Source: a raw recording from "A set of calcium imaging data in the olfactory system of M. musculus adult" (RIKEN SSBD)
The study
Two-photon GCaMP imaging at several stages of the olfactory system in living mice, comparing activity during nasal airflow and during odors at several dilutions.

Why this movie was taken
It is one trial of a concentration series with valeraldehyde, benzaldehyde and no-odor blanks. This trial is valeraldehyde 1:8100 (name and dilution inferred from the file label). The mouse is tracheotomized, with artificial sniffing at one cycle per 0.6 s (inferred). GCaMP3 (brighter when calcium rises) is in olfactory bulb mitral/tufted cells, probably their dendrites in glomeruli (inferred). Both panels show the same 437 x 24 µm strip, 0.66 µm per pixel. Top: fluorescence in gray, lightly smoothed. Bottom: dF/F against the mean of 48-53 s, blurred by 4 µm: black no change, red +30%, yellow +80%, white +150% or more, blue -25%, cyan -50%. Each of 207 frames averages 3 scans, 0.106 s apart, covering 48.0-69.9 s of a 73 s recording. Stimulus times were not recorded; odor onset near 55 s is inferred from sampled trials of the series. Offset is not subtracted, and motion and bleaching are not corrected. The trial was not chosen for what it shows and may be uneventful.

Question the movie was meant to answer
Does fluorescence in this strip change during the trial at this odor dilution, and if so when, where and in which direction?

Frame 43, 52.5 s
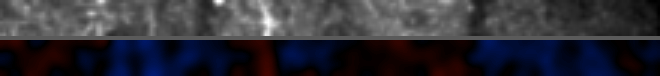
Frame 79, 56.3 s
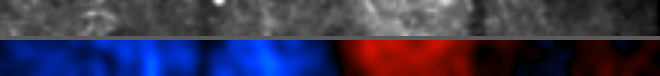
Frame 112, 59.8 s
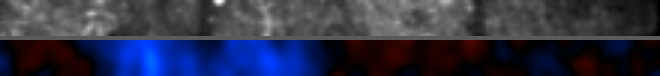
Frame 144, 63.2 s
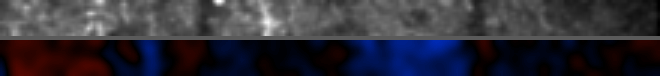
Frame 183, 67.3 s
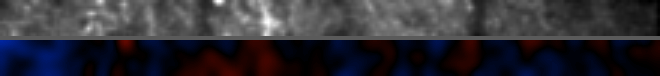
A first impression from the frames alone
Suppression stays flat and deep while the neighbouring excitation runs down. Seen: the thin-process tufts deepen over roughly the first sniff or two after 55.2 s, then hold a nearly constant plateau until about 61.9 s in the kymograph. Over the same period the excited glomerulus's pulses fall about threefold (earlier notes: 68% to 22%). At 58.6 and 60.4 s that glomerulus is at or near baseline between pulses, yet both neighbours remain strongly dim. Inference: if inhibition from this glomerulus set the suppression, it should weaken with the excitation or ripple with each sniff. The plateau instead points to another source: inhibition driven by glomeruli outside the strip, or odor molecules blocking or inversely agonizing receptors so that sensory neurons lose their airflow-driven and spontaneous input. Established: odor antagonism at receptors is known in sensory neurons. A dim floor where tufts have almost no calcium left to lose could also flatten the plateau, and the unsubtracted offset compresses the apparent depth.

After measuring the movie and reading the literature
One glomerulus stays dim as its neighbour's excitation fades
In two of two valeraldehyde trials in one mouse, one patch of smell-processing dendrites stayed evenly dim for about six seconds of odor while a nearby odor-excited patch faded to roughly a quarter or less of its early level; a second dimmed patch partly recovered, and the cause was not tested.

Not tested, and needed for any cause: sensory-axon calcium in the same glomeruli, receptor or GABA block, glomeruli outside the strip, and a true detector offset. The record holds none. What follows is one strip in one mouse.

Mitral and tufted dendrites here pulse with every artificial sniff even without odor. Valeraldehyde excites one glomerulus, G3, and dims two tufts to its left. The first reader said both hold a flat plateau while G3 runs down. One does, in 2 of 2 valeraldehyde trials: G1 keeps 0.99 and 0.98 of its early depth while G3 falls to 0.27 and 0.10. The other does not: G2 keeps only 0.71 and 0.69 and still ripples with each sniff, while G1's ripple falls from 0.106 to 0.013 without reversing phase. A narrower region gives the same result. Drift, saturation and repeated frames do not explain it, and neither averaging nor smoothing is large enough; the gray display does exaggerate depth (-0.32 against about -0.19 in the colour panel).

Flatness does not prove a separate source. G1 may have little left to lose: threefold more odor goes no deeper and its column differences shrink to slope 0.28. But this floor is incomplete: the plateau is above the fitted fixed point, a small ripple persists, and column structure remains. A saturating effect of G3 would also look flat.

Across the 5 trials, G1's depth does not follow G3's strength: with benzaldehyde 1:900 G3 is about twice as excited and G1 half as dim, and at 1:100 G1 is excited. Different odors bring different direct input, which limits this. Against independence, in benzaldehyde 1:900 G1 moves opposite to G3 sniff by sniff (first-difference r -0.87). That is mostly not significant without the last sniff or with shifted windows, but I cannot dismiss it. G2's apparent tracking of G3 in valeraldehyde is a shared slow trend that vanishes on differencing. The blank is not clean.

I therefore hold that G3's momentary strength alone does not set G1 (0.75). Whether network inhibition or lost sensory drive does is open (inference).

Moran and colleagues (PMC8059884) already describe suppressed tuft calcium, often with reduced glutamate, and name the same candidate causes. What is left is a small dissociation between two neighbours. The probable source, Iwata et al. 2017, was not readable, and the file label suggests its Fig. 6 or S6 may plot these traces (inference).

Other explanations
1. G3 inhibits its neighbours in proportion. G1: against - flat in 2 of 2 valeraldehyde trials; excited in Bz 1:100. For - Bz 1:900 anti-correlation (rank r -0.83), and saturation could hide it in valeraldehyde. G2: for - r with G3 -0.66 and -0.83, -0.96 in Bz 1:900 and -0.78 in Bz 1:100. Against - these are shared slow trends: in valeraldehyde the first-difference r is +0.28 and +0.10; in Bz 1:900 G2 exceeds baseline while G3 is still +0.57. About 0.2 as sole cause.

2. Antagonism or inverse agonism at receptors. For - airflow ripple is lost without reversing; drop follows ripple across columns, r 0.98, though both may just scale with brightness. Published suppressive tuft calcium often comes with reduced glutamate. Against - no axon signal here; postsynaptic silencing predicts the same. About 0.35.

3. Tonic inhibition from glomeruli out of view. For - published M/T suppression persists with CGP35348 and is eliminated with APV+NBQX, so it needs glutamatergic transmission; but that block also removes excitatory drive. Against - no source seen. Within the 0.5 for network inhibition.

4. Valve-locked flow or residual odor. For - the blank responds in about the same window. Against - G1 suppression is about three times deeper with valeraldehyde (-0.314, -0.276 against -0.088), and G2 ripple is kept in the blank (0.101 of 0.112). Contributor, about 0.1.

5. Focus shift, drift or bleaching. Against - opposite signs in adjacent glomeruli, 0-1 pixel drift, abrupt release. Below 0.03.

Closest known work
Nearest opened: PMC8059884 (Moran et al. 2021). Same - suppressive calcium in M/T tufts under artificial inhalation, often with reduced glutamate; authors name receptor-level inhibition, adaptation and circuit causes. Differs - in the passages read, no comparison of a flat suppressed glomerulus with a neighbour running down. That comparison, in 2 trials of one mouse, is all that is left as new.

PMC8578712 (opened passages): M/T suppression persists with CGP35348 and is eliminated with APV+NBQX; pharmacology, not time course against a neighbour.

PMC11908152 (opened passages): M/T suppression across concentration in awake mice, attributed to intra- and interglomerular inhibition. It reports higher excitation with higher suppression in subsets of glomeruli, unlike the unchanged G1 depth here.

PMC6367436 (opened passages): strong lateral inhibition is scarce, from a handful of unorganized glomeruli.

PMC13116878 (opened passages): basal glomerular activity depends on spontaneous and airflow-evoked sensory spiking.

PMC7335155 (opened passages): mixture antagonism in sensory neurons, not single-odor loss of airflow drive.

Not opened: Inagaki et al. 2020 Cell Rep (title in references of), the main lead for receptor-level inhibition; Economo et al. 2016 PMC6474342 and PMC7406285, tried and not in the open collection.

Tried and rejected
A check printed nothing; rerun as a check. Its sniff table used 0.627 s windows; the period was then measured as 0.599 s and the comparison redone. Several correlations were tried with only 9 sniffs each and no correction for multiple tests, so p values are descriptive.

Results against my reading: Bz 1:900 G1-G3 anti-correlation (rank r -0.83, p 0.010; first-difference -0.87, p 0.005). My first report omitted it. Dropping the last sniff gives r -0.39, -0.49, -0.61 for three window offsets, none significant; first-difference -0.77 (p 0.042), +0.12, -0.47. G2's agreement with G3 in valeraldehyde did not survive differencing. Floor: plateau above the fit fixed point, residual ripple and column structure. G1 was the only tuft tested that was flat; G2 was not.

Crosstalk from G3 into G2's ripple: rejected, because the side nearer G3 ripples less (0.056) than the streak (0.084) and the ripple exists in the blank.

Could processing produce it? Averaging 3 scans (0.106 s) is short against a 0.6 s sniff; smoothing of about 4 um is small against G1 (about 17 um wide at 0.22 um per panel pixel), and the result holds with a narrower region. Black-level removal exaggerates depth, and a constant offset cannot create or remove a slope's sign. The strip excerpt hides any off-strip source, and the 48-53 s baseline affects depth, not the trend.

